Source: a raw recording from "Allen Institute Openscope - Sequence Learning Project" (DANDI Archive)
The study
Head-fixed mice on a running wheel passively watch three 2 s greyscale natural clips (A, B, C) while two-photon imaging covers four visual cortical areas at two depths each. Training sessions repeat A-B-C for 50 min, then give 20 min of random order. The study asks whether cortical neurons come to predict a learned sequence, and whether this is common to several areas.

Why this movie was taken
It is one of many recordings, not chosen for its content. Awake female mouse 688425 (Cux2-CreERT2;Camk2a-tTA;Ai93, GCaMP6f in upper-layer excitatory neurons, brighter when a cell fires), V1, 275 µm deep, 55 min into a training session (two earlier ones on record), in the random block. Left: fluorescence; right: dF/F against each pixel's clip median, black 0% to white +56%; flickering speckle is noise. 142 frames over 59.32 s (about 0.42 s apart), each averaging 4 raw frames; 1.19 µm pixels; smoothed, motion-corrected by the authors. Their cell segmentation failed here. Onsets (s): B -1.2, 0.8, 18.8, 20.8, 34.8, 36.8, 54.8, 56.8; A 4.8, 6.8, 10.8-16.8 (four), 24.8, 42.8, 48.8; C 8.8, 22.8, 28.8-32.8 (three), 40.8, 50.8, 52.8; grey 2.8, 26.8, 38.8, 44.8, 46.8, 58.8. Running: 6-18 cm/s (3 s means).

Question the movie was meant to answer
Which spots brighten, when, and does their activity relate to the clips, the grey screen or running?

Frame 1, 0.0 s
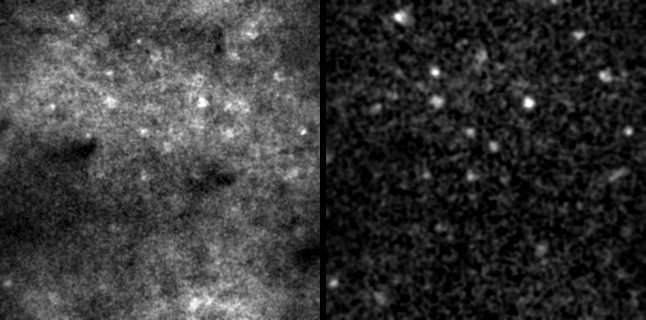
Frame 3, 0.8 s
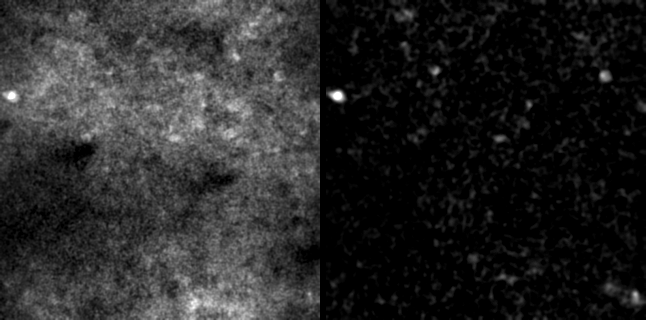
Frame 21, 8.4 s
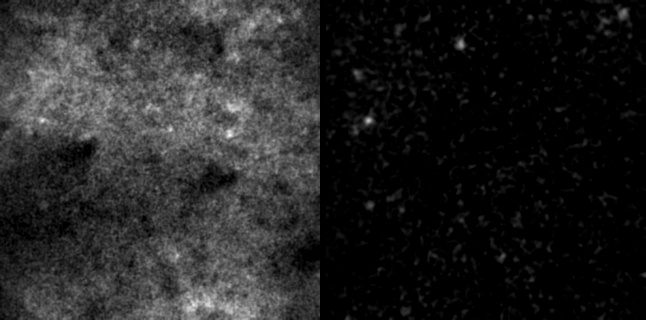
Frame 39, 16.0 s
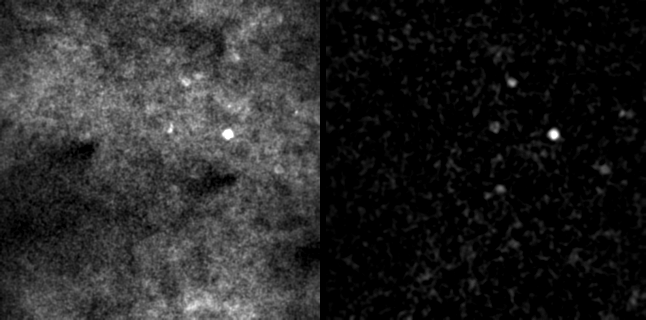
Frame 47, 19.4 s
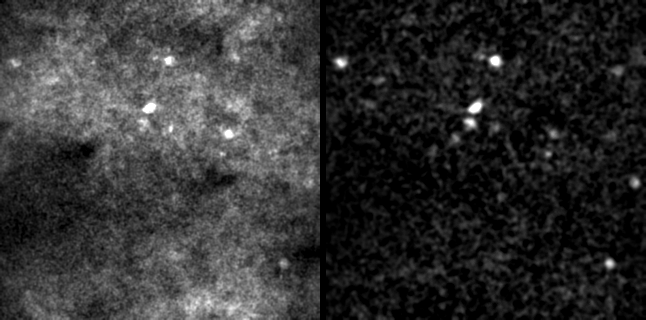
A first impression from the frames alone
The late-B neuron is strong in all four immediate repeats of B and less dependable when B follows another clip. Seen: the neuron is clear in the four B passes that follow B (2.1, 22.3, 38.3 and 58.1 s). Of the three passes known to follow another clip, it is weak after A (20.2 s), silent after C (34.8 s pass) and present but second to a neighbour after C (56.4 s). The predecessor of the opening pass is not listed. Inference: its variable gain may depend on the previous clip rather than on random state, as in repetition facilitation, release from inhibition or a mixed response to two clips. This is the opposite of simple adaptation. With only seven classifiable passes, chance or slow state drift remains plausible.

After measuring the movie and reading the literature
One B-tuned neuron; repeat preference is unproven
One cell in mouse visual cortex lights up late in movie clip B in six of eight showings and in none of 22 showings of anything else, but the idea that it answers better when B has just been shown rests on only two missed showings and is no more than chance would give among the cells in view.

First, what is missing: the claim needs many B passes of this cell sorted by preceding clip, with gaze and pupil. Neither is in the six movies. The selection test that could be run came out against a special effect.

The neuron is real. At pixel (202,103) one footprint brightens about 1.2-1.7 s into clip B, above 4 sigma in six of eight B passes and in none of 22 passes of A, C or grey.

The extra claim concerns what came before. After B, peaks were 0.52, 0.37, 0.50 and 0.25 dF/F; after another clip 0.11 (A), 0.06 (C) and 0.35 (C). Both poor passes are first passes, as the first reader said. But 56.4 s is a full first response, about equal in summed signal to the repeat after it (0.48 vs 0.43). The two passes after C disagree, so predecessor identity alone fails. The opening pass is strong and cannot be classed.

How surprising is this? Permuting labels gives 0.057 on the main peak measure and 0.029-0.114 across the footprint's pixels. Among 23 B-responsive cells none reaches 0.057 when about 1.3 would by chance; with another detection 1 of 19 does, this cell, when 1.1 would. Three of 23 cells favour repeats this way and four show the mirror image. Thirteen of 23 lean to repeats, p=0.40. Against my reading, this is the most repeat-favouring B cell and the only one with all four repeats and at most one first pass. In the same movie C (15 of 21 cells, p=0.018 uncorrected, clustered in time) and A (8 of 12, p=0.07) also lean to repeats; other movies are mixed.

Running does not track the response (rho 0.04, n=8). Among the seven passes the rest of the field was most active at 56.4 s, where the cell answered, and least at 36.2 s, where it failed, but over all seven the correlation is weak (rho 0.38, p=0.40). Shared state or gaze remains untested.

Averaging four raw frames skips none and can change a peak 1.5-1.8 fold (simulation); that affects 56.4 vs 58.1 s but cannot alone create the near-silence at 36.2 s. The one-minute excerpt is what leaves only seven usable passes.

The best account is ordinary gain variability of a sparse, time-locked movie response, as described in PMC8397750. Sensitising V1 cells exist (PMC8873261), so a history effect is possible; these passes cannot show it. No paper from this dataset was found.

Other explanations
1. Real gain dependence on an immediate repeat (facilitation, release from inhibition, sensitisation), about 10%. For: 4/4 vs 1/3 clear. In the same movie other clips lean this way: C 15 of 21 cells, p=0.018 uncorrected, two of three repeats in one block; A 8 of 12, p=0.07. In other movies, A: rec_16015314 9 of 12 lean to repeats, rec_16015802 6 of 15, rec_16015214 1 of 7; C: 3 of 4 and 11 of 23. Mixed. Against: a full first response at 56.4 s; no B population effect.
2. Dependence on the identity of the previous clip, about 3%: the two passes after C disagree (0.06, 0.35).
3. State: gaze, pupil, arousal, running, about 7%. Running rho 0.04, n=8. The pass at 56.4 s is the most active of seven for other cells (42 vs 17-28) and 36.2 s the least (17); over all seven rho is 0.38, p=0.40, so shared excitability could explain the split first passes but is unproven. Gaze and pupil not available.
4. Time drift or bleaching, about 1%: rho -0.36, p=0.39.
5. Neighbour bleed, motion, averaging or excerpting, about 1% for the misses: all raw frames are averaged, none skipped; but the 59 s excerpt is why there are only seven classifiable passes.

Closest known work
Nearest: PMC8397750 (passages opened): mouse V1 L2/3, repeated natural movies; sparse episodes, stable in time, variable in gain, with high trial-to-trial variability. Same: fixed late time, variable size. Differs: emphasis on weeks, not sorted by preceding clip. Left as new: only a possible dependence on the previous clip, which is not shown here.
PMC8873261 (passages opened): V1 pyramidal cells depress or sensitise over seconds of high contrast in about equal numbers. Differs: continuous 10 s stimulus, ten-trial averages, not repeated clips.
PMC10849505 (passages opened): V1 L2/3 sequence learning, little ordinal prediction error, slow drift within a session. Differs: gratings, no immediate movie repeats.
PMC12803279 (passages opened): local vs global context and repetition in V1. Differs: oddball sequences of simple stimuli.
PMC8397766 (abstract only): drift of natural-movie responses across sessions.

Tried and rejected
Motion, duplicate frames, neighbour bleed, running and linear drift do not explain the two misses. Carry-over from the previous B can add about 0.1 at 2.1 s, not the rest. The claim that the 56.4 s response is larger than its repeat was narrowed to about equal after the bin-phase simulation. A B population effect was rejected. The first cell detection missed the target; finer spacing recovered it. The selection test was run under two detections because the first gave 0 cells. Cross-day matching works at field level (43% of matched sites active vs 23% at random shifts) but does not identify the target.

